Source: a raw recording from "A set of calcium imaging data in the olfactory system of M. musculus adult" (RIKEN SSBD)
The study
In vivo two-photon GCaMP imaging of sensory neurons, their axon terminals in glomeruli, and mitral/tufted cells, comparing activity during nasal airflow and during odors at several dilutions.

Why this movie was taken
It is one recording of many in that comparison, not chosen for what it shows. It films mitral/tufted cells (dendrites in glomeruli, inferred) in a living mouse; the GCaMP variant is not recorded. Odor (benzaldehyde 1:100000) and periodic airflow (one artificial sniff per 0.6 s) are inferred, mainly from file labels. Both panels show the same 509 x 24 µm strip, 0.66 µm per displayed pixel. Top: gray fluorescence. Bottom: dF/F against the mean of 41-46 s, 4 µm blur: black no change, red +30%, yellow +80%, white +150% or more, blue -25%, cyan -50%. There are 188 frames, 0.106 s apart, each the mean of 3 scans, covering 41.0-60.8 s of a 315 s recording. Stimulus times were not recorded; the first of six presentations is inferred to start at about 48 s, from signals in sampled trials of the series. Detector offset is not subtracted; motion and bleaching are not corrected.

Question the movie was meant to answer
Does fluorescence in this strip change with the sniff cycle or around the inferred odor time, and if so where, when and in which direction?

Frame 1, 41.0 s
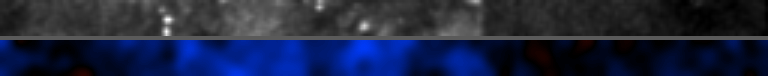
Mitral and tufted cells, the output neurons of the olfactory bulb, are being filmed here, probably through their apical dendrites. Each of these cells typically sends one dendritic tuft into a glomerulus, where axons of sensory neurons sharing one odorant receptor release glutamate onto it. Periglomerular and granule cells add inhibition, so an odor can raise or lower output activity. Sensory neurons are also known to respond to airflow pressure (PMC8007577), so sniffing alone can impose a rhythm. GCaMP reports the resulting calcium, a filtered proxy for depolarization and firing. The experiment asks whether these cells follow each 0.6 s sniff, and whether dilute benzaldehyde, expected near 48 s, adds to, suppresses or reshapes that activity.

Now, before the inferred odor, the brighter tissue shows diffuse, neuropil-like patches and a few compact bright spots. A central patch, and the tissue from there to a straight edge, probably a join between scan regions, sits roughly 10-20% below its own 41-46 s mean. The patch at the far end is already close to its mean, as is the dimmer stretch beyond the join. Calcium in several neighbouring tufts is thus at a low point, perhaps the trough of a sniff-driven cycle that the far end is already leaving. One frame cannot separate this from slow spontaneous activity or tissue movement, and it is not evidence of inhibition.

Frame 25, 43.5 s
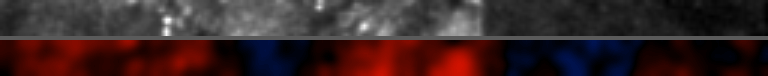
Before the inferred odor time, calcium in the putative mitral/tufted tufts pulses about once every 0.6 s, and neighbouring patches are slightly out of step. The patch beside the join completes four cycles, peaking at 41.1, 41.7, 42.4, 42.9 and again at 43.5 s, with lows between, and swings about 20% either way. The central patch swings 15-30% up and 20-25% down, the far end about 12-15%. At 42.3 s and again at 43.5 s, the far end and join patch are raised while the center is below its mean. At 43.1 s the center is high and the far end slightly low.

The far end rises first, the join patch just after, and the center about 0.1 s later. That supports the earlier trough reading and suggests sniff-locked input with glomerulus-specific latency, perhaps shaped by local inhibition; with artificial inhalation, mitral/tufted cells are known to vary widely in latency (PMC6597857). The compact spots stay within about 1 µm, so large sideways movement is not the cause. The outer, dimmest half of the dim stretch also follows the rhythm, weakly (about 4-5%), in time with the tufts.

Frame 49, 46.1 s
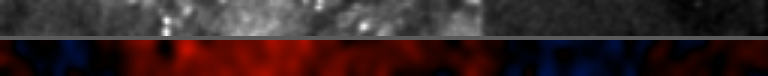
The putative mitral/tufted tufts are still following a fast calcium rhythm with staggered timing, and no new response appears before the inferred odor. Nearly all the brighter tissue falls together near 44.0, 44.5, 45.1 and 45.7 s, with a pulse between each pair of lows, so the interval is close to 0.6 s and matches the inferred sniff. The join patch and center swing most, by about 20% either way. The central patch is raised alone at 44.4 s, most patches are up at 44.8 s, and at 45.2 s the far end and the join patch are already raised again while the center is still low. By 46.1 s the center is high and the far end back at its mean.

The far end rises first in each cycle, the join patch soon after and the central patch last, by about 0.1 s. This supports sniff-locked input with local delays. A bright compact spot changes about half as much as the tissue around it, which argues only weakly against a common brightness or focus artifact, because an added signal is a smaller fraction of a bright baseline. The order among patches argues against it more strongly.

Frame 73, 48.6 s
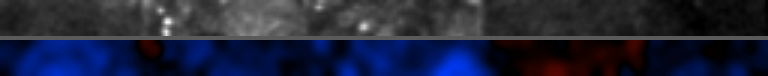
The putative mitral/tufted tufts keep cycling through the inferred odor onset near 48 s, with no clear added response so far. The join patch peaks at 46.5, 47.2, 47.8 and 48.3 s, at +17-20% each time, with lows of about -20% near 46.9, 47.5, 48.1 and 48.6 s. The pulses at 47.8 and 48.3-48.5 s are no larger than those before 47 s in any patch, so if odor was delivered at 48.0 s it had not yet altered calcium here.

The order is unchanged: at 48.2 s the central patch is about 25% low while the far end and join patch have recovered, and the center peaks only at 48.5 s. The low at 48.6 s falls one cycle after the previous trough and is no deeper, so it marks the pause between sniff-driven inputs, not odor-evoked inhibition. The outer half of the dim stretch keeps its weak rise and fall with the tufts, while its other half is nearly flat.

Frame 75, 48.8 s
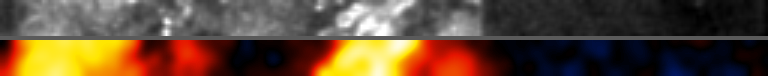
A much larger calcium rise now breaks out of the ongoing rhythm in selected putative mitral/tufted tufts, the first good candidate for an odor response. Within about 0.2 s of the trough at 48.6 s, the far-end patch climbs to roughly +80-100% and a patch between the central and join patches to +100-130%, several times the earlier swings. They are about 75 and 50 µm wide, in the size range of single mouse glomeruli (median effective diameter about 78 µm, PMC12686850), and both lead. The join patch is still low at 48.7 s and reaches about +35% at its core only at 48.8 s. The central patch first dips about 20%, then only returns to baseline; given its usual lag, this is probably its sniff trough rather than odor-evoked inhibition.

The rise starts at the expected phase of a 0.6 s cycle, so benzaldehyde probably strengthens sniff-timed sensory input to particular glomeruli. A spontaneous burst remains possible until later sniffs are seen. Compact spots beside the far-end patch stay in place and the dim stretch stays near baseline, arguing against movement.

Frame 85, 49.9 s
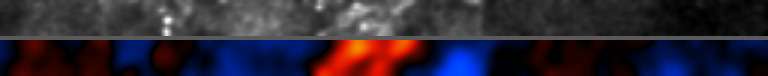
The putative mitral/tufted tufts now repeat the large response on a second cycle, so a single spontaneous burst becomes less likely and sniff-timed odor input more likely. After peaking near +120% at 48.9 s, the far-end and strongest patches fall to about +30-40% at 49.3 s, then climb again, the far end to +95% at 49.5 s and the strongest to about +117% at 49.6 s, as high as before. A narrow patch beside the compact spots joins in, at +60% and then +40%. The join patch rises too, to +33% and +27%, somewhat above its usual +18%. The central patch peaks later, near +45% at 49.1 s and +28% at 49.7 s, dipping slightly below its mean between, which confirms its lag.

By 49.9 s the far end is near baseline, but the strongest patch holds about +28%. The raised trough at 49.3 s needs no sustained firing: both patches lose most of the rise within 0.3 s in each cycle, so the next sniff probably arrived before calcium and GCaMP had finished decaying. The smaller second response at the far end may reflect adaptation or local inhibition. The join patch's fall to about -20% matches its pre-odor troughs, so it does not by itself show suppression.

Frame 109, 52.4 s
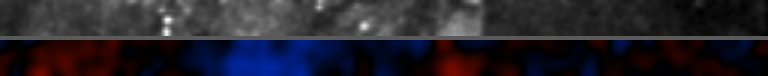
As the extra response fades from the strongly driven tufts, the neighbouring join patch is transiently suppressed. Its expected pulse at 50.1 s stops near its mean (-1%, against +17-21% on earlier sniffs), and at 50.5 s it reaches -28%, its deepest low so far. Its next pulses recover stepwise: +5% at 50.8, +10% at 51.4 and about +15% at 51.9 s. The center (+25% at 50.2 s) and far end (+16% at 50.1 s) keep pulsing, so a weaker sniff or general bleaching would not explain it. Inhibition from the strongly driven glomeruli is plausible, as mitral/tufted glomeruli are known to be more suppressed when others are more excited (PMC11908152); adaptation or an after-hyperpolarization within that glomerulus is also possible, since it too had been slightly boosted.

The strongest patch makes a third, much smaller pulse at 50.1 s (+33%). At 50.9 s (+22%) it is back in its ordinary range, and it swings below its mean at 51.2 and 51.7 s with +8% between, so those lows are cycle troughs. The odor-time increase thus spans two large pulses and a weak third. Odor removal, receptor adaptation or local inhibition could each end it, and with unrecorded stimulus times they cannot be separated.

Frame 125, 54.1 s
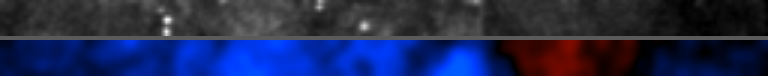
The putative mitral/tufted tufts keep cycling, and no response comparable to that at 48.8-49.9 s returns. The central patch peaks three times, near 52.7, 53.3 and 53.8 s (about +15%), with lows of roughly 20-25% at 53.0, 53.5 and 54.1 s, one calcium pulse per 0.6 s sniff. The far end is again ahead, slightly raised at 53.6 s while the center is low. The join patch is back to +13-16% pulses, so its suppression has largely lifted. At 53.3 s one small part of the patch that responded most strongly to the inferred odor reaches about +35%, but the patch as a whole only +15%, an ordinary sniff pulse.

The broad low at 54.1 s, deepest beside the join (about 30%), falls at the usual trough phase, so it does not show lasting suppression. The dim stretch divides in two: its outer half rises and falls weakly with the tufts (about 4%), while part of the half next to the join does the opposite and rises 15% at 54.1 s. The outer half may hold sparse tufts or catch their out-of-focus light. The opposite change could be airflow-inhibited neuropil or sniff-linked focus movement, though the compact spots stay in place.

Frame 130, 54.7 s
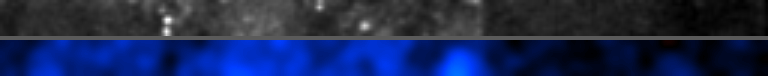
The putative mitral/tufted tufts run through one nearly complete calcium cycle, from one trough at 54.1 s to a matching trough at 54.7 s. The join patch and far end recover first, already above their means at 54.2 s while the central patch is still about 20% low. They peak near 54.3 s, at roughly +15-25%. The central patch reaches about +20% only at 54.4 s, when the far end is back near baseline. All then fall together, to about 20-35% low.

This directly shows the 0.1 s central lag previously inferred by folding. Because both ends lead the middle, it fits separate glomerular latencies better than a wave sweeping along the strip. The patch that responded most strongly near the inferred odor gains only about 10%, so no boost remains.

The dim stretch is raised at 54.1-54.2 s but not at 54.7 s, the same phase, which weakens my suggestion that it holds tufts with a fixed, different sniff phase.

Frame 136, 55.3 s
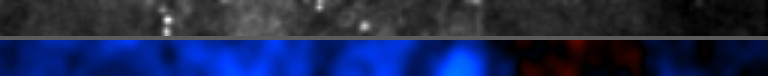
The putative mitral/tufted tufts complete another calcium cycle, from trough at 54.7 s to trough at 55.3 s, in the same order as the last one. The far end recovers by 54.8 s, while the central patch is still sinking to about 30% low. The join patch follows, about +20% at 54.9-55.0 s. The central patch peaks last, near +20% at 55.1 s, when the far end has already fallen just below its mean. Two consecutive cycles thus show the 0.1-0.2 s central lag, probably reflecting fixed glomerular differences in sniff-driven input.

The central patch falls about as fast as it rises, roughly 40 percentage points in 0.2 s. That would need a fast GCaMP and brief dendritic activation; axial movement could contribute, though the stagger argues against it as sole cause. The odor-responsive patch reaches only about +10%, so no boost returns. The outer half of the dim stretch again rises and falls with the tufts, by about 4%, while the half beside the join changes little and slightly late.

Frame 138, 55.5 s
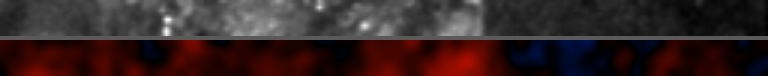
The putative mitral/tufted tufts start a third consecutive calcium cycle, as expected 0.6 s after the last one, probably as the next sniff reaches the sensory neurons. From the shared low at 55.3 s, the far end is first above its mean at 55.4 s, while the central patch is still about 20% low. The join patch makes the largest climb, from about -35% to +20% in 0.2 s. By 55.5 s the central patch has also reached about +10%, so nearly all the brighter tissue is active together.

The odor-responsive patch is still about 15-20% low at 55.4 s, late like the center, yet it led alongside the far end at 48.8 s. Odor may therefore have advanced its activation as well as enlarging it, as stronger sensory input is known to do in these cells; one cycle is weak evidence. Compact spots stay in place. The dim stretch shows only weak, mixed changes.

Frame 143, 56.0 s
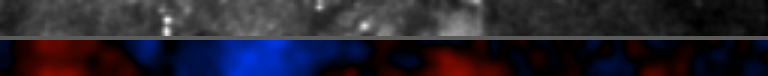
The putative mitral/tufted tufts finish a third sniff-period calcium cycle and begin a fourth, and they now switch off in the same order as they switch on. The far end and join patch fade first, about 5-10% below their means by 55.7 s. The central patch peaks later, near +20% at 55.6 s, and is still raised at 55.7 s. It reaches about 25% low only at 55.9 s and stays low at 56.0 s, when both ends are already back to about +10%. The whole central pulse is thus delayed, probably by later sensory input or slower local drive, rather than simply prolonged.

The odor-responsive patch falls early with the ends, but it rises between them and the center: at 55.9 s it is still about 20% low while the far end is recovering, and at 56.0 s it is near its mean while the center is still low. An early fall therefore says little about whether odor advanced its rise at 48.7 s, which remains a one-cycle observation. The compact spot inside it dips slightly less than the surrounding neuropil. No odor-sized response returns.

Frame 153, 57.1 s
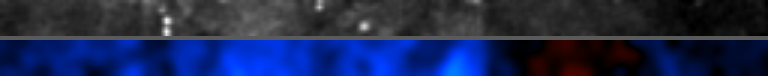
The putative mitral/tufted tufts complete the fourth sniff-period cycle and a fifth, and the broad trough at 57.1 s comes 3.0 s after the one at 54.1 s, exactly five 0.6 s intervals. Timing this regular fits paced airflow better than slow spontaneous activity. The stagger persists: at 56.4 s only the core of the central patch stays slightly raised while the far end and join patch are about 10% low, and at 56.6 s the center is about 25-30% low while the far end has recovered. At 56.8 s nearly all tufts are active, the join patch most (about +20%), but by 56.9 s the far end has dropped and the center holds near +10%.

The odor-responsive patch is already slightly low at 56.2 s, again fading early, and reaches only about +6% at 56.8 s, so no boost returns. The join patch's fall to about -30% at 57.1 s matches earlier troughs, not suppression. In the dim stretch the outer half follows the tufts, about +3% at 56.8 s and -5% at 57.1 s, while part of the half beside the join does the opposite, weakly.

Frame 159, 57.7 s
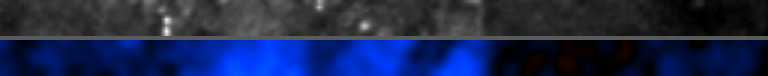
The putative mitral/tufted tufts complete a sixth sniff-period cycle in the same order, and the join patch shows its pulse shape clearly. Its calcium climbs from about -30% to +25% between 57.1 and 57.3 s, then takes about 0.4 s to sink to roughly -25%. Fast rise and slower fall suit a brief sensory volley followed by calcium clearance and GCaMP decay, so the equal rise and fall seen in the center at 55.3 s is not general. The far end also recovers early, while the central patch is still about 25-30% low at 57.2 s and peaks near +12% at 57.4 s.

The odor-responsive patch barely exceeds its mean (about +3%), whereas near the inferred odor it reached about +118%. The join patch differs: its sniff pulse alone brings it to about +20%, against only +33% at its odor-time peak. Airflow and odor therefore probably weight these glomeruli differently, which a uniformly stronger sniff would not explain. The outer half of the dim stretch rises about 3% with the tufts and is about 6% low at the 57.7 s trough.

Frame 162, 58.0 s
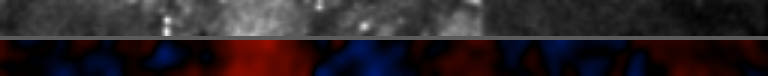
The putative mitral/tufted tufts begin a seventh sniff-period cycle in the usual order, but the odor-responsive patch joins it only weakly. Within about 0.1 s of the 57.7 s trough, the far end rises to roughly +10% and the join patch jumps from about -20% to +11%, while the central patch is still about 20% low. The center then makes most of its climb in one step by 57.9 s and peaks last, near +13% at 58.0 s, when the far end is already back around its mean and the join patch is fading.

The odor-responsive patch recovers only from about -20% to -5%, a swing about half its pre-odor size, and never passes its mean. Its sniff peaks have shrunk from about +6% to +3% to this, while its neighbors keep pulsing. Local adaptation or inhibition after the odor could weaken its drive, but this is a small trend over a few cycles. Bleaching alone would not so selectively spare the neighbors. The outer half of the dim stretch again rises with the tufts, from about -6% to +4%.

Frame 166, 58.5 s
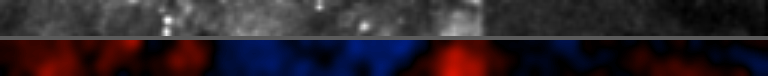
The putative mitral/tufted tufts complete the seventh sniff-period cycle and start an eighth. The broad trough at 58.3 s falls seven 0.6 s intervals after the one at 54.1 s, again fitting paced airflow. The far end fades first and recovers first: it is near its mean by 58.4 s, when the central patch is only reaching its low of about -27%. By 58.5 s the far end (about +8%) and join patch (about +20%) are active while the center remains about 7% low. The sharp divide between raised and low neighboring tissue suits separate glomerular inputs.

The central patch sinks some 40 percentage points over about 0.3 s, with its steepest drop about 18 points in 0.1 s, and then regains about 20 points in the next 0.1 s. Its rise and fall stay nearly symmetric, unlike the join patch, whose rise is clearly faster than its fall. A more spread-out input could make the central pulse rounder, as could mixed signals from several cells.

The odor-responsive patch sinks to about -21% and is still about 8% low at 58.5 s, so its weak pulses may continue, but this cycle is unfinished.

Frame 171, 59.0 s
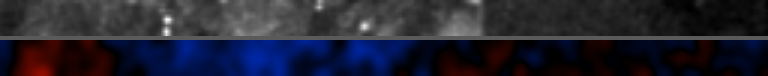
The putative mitral/tufted tufts finish an eighth sniff-period calcium cycle and begin a ninth, with the broad trough at 58.9 s falling eight 0.6 s intervals after the one at 54.1 s. The center gains over 20 percentage points by 58.6 s and holds near +17% at 58.7 s, when the far end is already slightly low and the join patch near its mean. At 58.8 s the center alone is still near baseline, and at 59.0 s the far end is back to about +5% while the center remains about 10% low. This again suits a delayed central input.

The odor-responsive patch recovers from about -20% to its mean, then falls to about -22%. It still pulses, so its sniff drive persists, but with lower peaks than before the odor time, while its troughs have changed little. Weaker drive, inhibition or bleaching could lower it, though the join patch shows no such decline. The join patch's low of about -25 to -30% is its usual trough and recovers within 0.1 s, so it is not lasting suppression.

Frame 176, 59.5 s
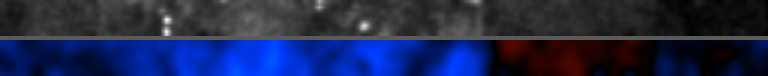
The putative mitral/tufted tufts complete a ninth sniff-period calcium cycle, reaching a broad trough at 59.5 s, nine 0.6 s intervals after the one at 54.1 s. The far end, already active at 59.0 s, is joined at 59.1 s by the rest of the brighter tissue, the join patch peaking near +20%. The center peaks about 0.1 s later, near +23%, and is still slightly raised at 59.3 s when both ends have dropped below their means. It then sinks to about -25%, while the far end is already easing back toward its mean, again fitting a delayed central input.

The odor-responsive patch climbs from about -8% to +10% by 59.2 s, so its peak has recovered for this cycle. Bleaching cannot reverse in this way, so cycle-to-cycle variation in drive contributes to its smaller pulses.

Part of the dim stretch beside the join rises about 10% as the tufts fall, again opposite in phase, while the outer half falls with the tufts. Sniff-linked focus movement could produce the opposite change.

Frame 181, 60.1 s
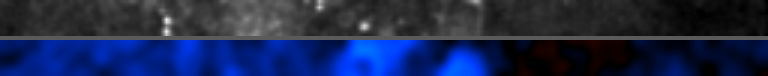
The putative mitral/tufted tufts run a tenth sniff-period calcium cycle, returning to a broad low at 60.1 s, ten 0.6 s intervals after the one at 54.1 s. The far end and join patch are active by 59.6 s, while the center is still about 15% low. The join patch peaks near +20% at 59.7 s. The center peaks at 59.8 s, near +10%, as the far end returns to its mean, and alone stays slightly raised at 60.0 s. It is only about 13% low at 60.1 s and may still be falling, as its usual lag predicts.

The odor-responsive patch barely pulses, reaching only about -8% before sinking to about -25%. Its recovery at 59.2 s therefore did not last, and a lower resting level is plausible again. Fluctuating local drive or inhibition could explain this; bleaching alone would not explain the brief recovery.

Part of the dim stretch beside the join loses its rise as the tufts activate and weakly regains it as they fall, again hinting at an opposite phase or focus movement.

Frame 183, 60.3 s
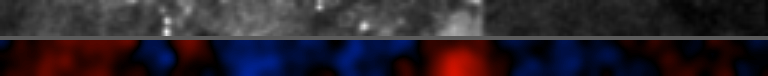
The putative mitral/tufted tufts begin an eleventh sniff-period calcium cycle, and the center behaves as its lag predicted. While the far end and join patch climb back toward their means at 60.2 s, the center sinks further, to about 25% low. By 60.3 s the far end is at about +8% and the join patch near +20%, up from about -20% in 0.2 s, while the center has only started to recover and is still about 10% low. Calcium falling in one tuft as it rises in its neighbors is hard to explain by a shared brightness or focus change, and suits sniff-driven input that probably reaches the central glomerulus later.

The odor-responsive patch, still about 20% low at 60.2 s, recovers to roughly -6%, so its sniff drive persists, but its peak may lie ahead and a lower resting level remains undecided. The dim stretch again splits: as the tufts activate, its outer half rises slightly (about +2%) while the half beside the join sinks to about -4%, which fits the weak opposite phase there.

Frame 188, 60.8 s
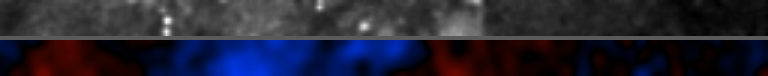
The putative mitral/tufted tufts complete the eleventh sniff-period calcium cycle and start a twelfth, with the broad trough at 60.7 s falling eleven 0.6 s intervals after the one at 54.1 s. The center peaks at 60.4 s, near +17%, and stays raised at 60.5 s as the far end drops below its mean. By 60.8 s both ends are back to about +6%, the join patch up from about -22%, while the center is still about 16% low.

The odor-responsive patch peaks just below its mean, then sinks to about -20%. Over the last 3 s its calcium averages about 10% lower than before the odor, mainly because its peaks are smaller, while the join patch is almost unchanged; weaker drive, inhibition or a slow local focus drift are likelier than bleaching. The outer half of the dim stretch follows the sniff rhythm weakly throughout, and part of the half beside the join runs opposite.

Overall, airflow probably drives these tufts throughout, with stable local delays. Near the inferred odor time, selected tufts add a large rise over about two sniffs, 48.7-49.9 s, and the join patch then loses its next pulse and recovers over about three sniffs. One presentation with unrecorded timing cannot prove that benzaldehyde caused either change.

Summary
Mitral and tufted cells carry the olfactory bulb's output. Each typically receives sensory input through a dendritic tuft in one glomerulus, shaped by local inhibition. Here the putative tufts pulsed once every 0.60 s throughout, before, during and after the inferred odor time, matching the inferred artificial sniff. The far-end patch rose first, the join patch about 0.03 s later, the odor-responsive patch about 0.07 s later and the central patch about 0.11 s later, probably because glomeruli differ in input timing or local drive. Swings averaged about 12% (far end) to 20% (center, join patch) either way.

At 48.7-49.1 s, a patch between the central and join patches and the far-end patch both reached about +120%, and a narrow patch between the far end and center about +60%. All surged again at 49.5-49.6 s, the far end more weakly, and the strongest patch made a small third pulse at 50.1 s. As this faded, the join patch lost its next sniff pulse: it reached -1% at 50.1 s instead of about +18%, fell to -28% at 50.5 s, and recovered over about three sniffs. The sniff rhythm then continued, with smaller pulses in the odor-responsive patch after about 54 s.

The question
Yes for change, less certainly for cause. Calcium changes at the sniff period throughout the brighter tissue, in both directions around the mean; 55.5 s shows nearly all tufts active, while 58.5 and 60.8 s show the ends raised and the center low. The outer, dimmest half of the dim stretch follows weakly in phase (about 4%), and part of the half beside the join runs weakly opposite (about 2%). Locking to airflow itself is inferred, since no airflow trace was recorded, and sniff-linked focus movement could contribute, especially to the opposite phase. Around the inferred odor time there is a local increase, strongest in two patches at 48.7-49.9 s, followed by a local decrease in the join patch at 50.0-51.4 s. The join patch's low at 49.9 s alone matches ordinary troughs; the missing pulse afterwards does not. One presentation with unknown timing cannot establish that benzaldehyde caused either change.

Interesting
1. The central patch rises after the far end in every cycle that could be timed, by about 0.11 s. Separate glomerular latencies are likely, since both ends lead the middle. I am confident of the lag but not of its cause, and it is about one frame long. Faster imaging with recorded airflow, plus sensory-terminal imaging, could separate late input from local processing.

2. Sniffing and the odor-time event weight tufts differently: the join patch has the strongest sniff rhythm but gained only about 10-15 points, while the far end has the weakest and gained about 110. The odor-responsive patch is in between before the odor. Receptor-specific odor input added to airflow drive is plausible, with moderate confidence. Repeated odor, clean-air and flow-strength trials would test it.

3. The join patch is suppressed just after its neighbors' large response, while the center and far end keep pulsing. Inhibition between glomeruli is plausible, because stronger excitation of some mitral/tufted glomeruli is known to go with stronger suppression of others (PMC11908152); adaptation within that glomerulus could also do it. I am confident of the dip, not of its cause. The other five presentations would show whether it repeats, and blocking local inhibition would test the mechanism.

4. The odor-responsive patch later pulses less, averaging about 10% below its pre-odor level by the last 3 s, with a brief recovery at 59.2 s. The decline appears only about 4 s after the boost, and the join patch does not share it, so bleaching alone is unlikely; adaptation, inhibition or slow focus drift remain, with low confidence. Odor-free recordings would measure drift.

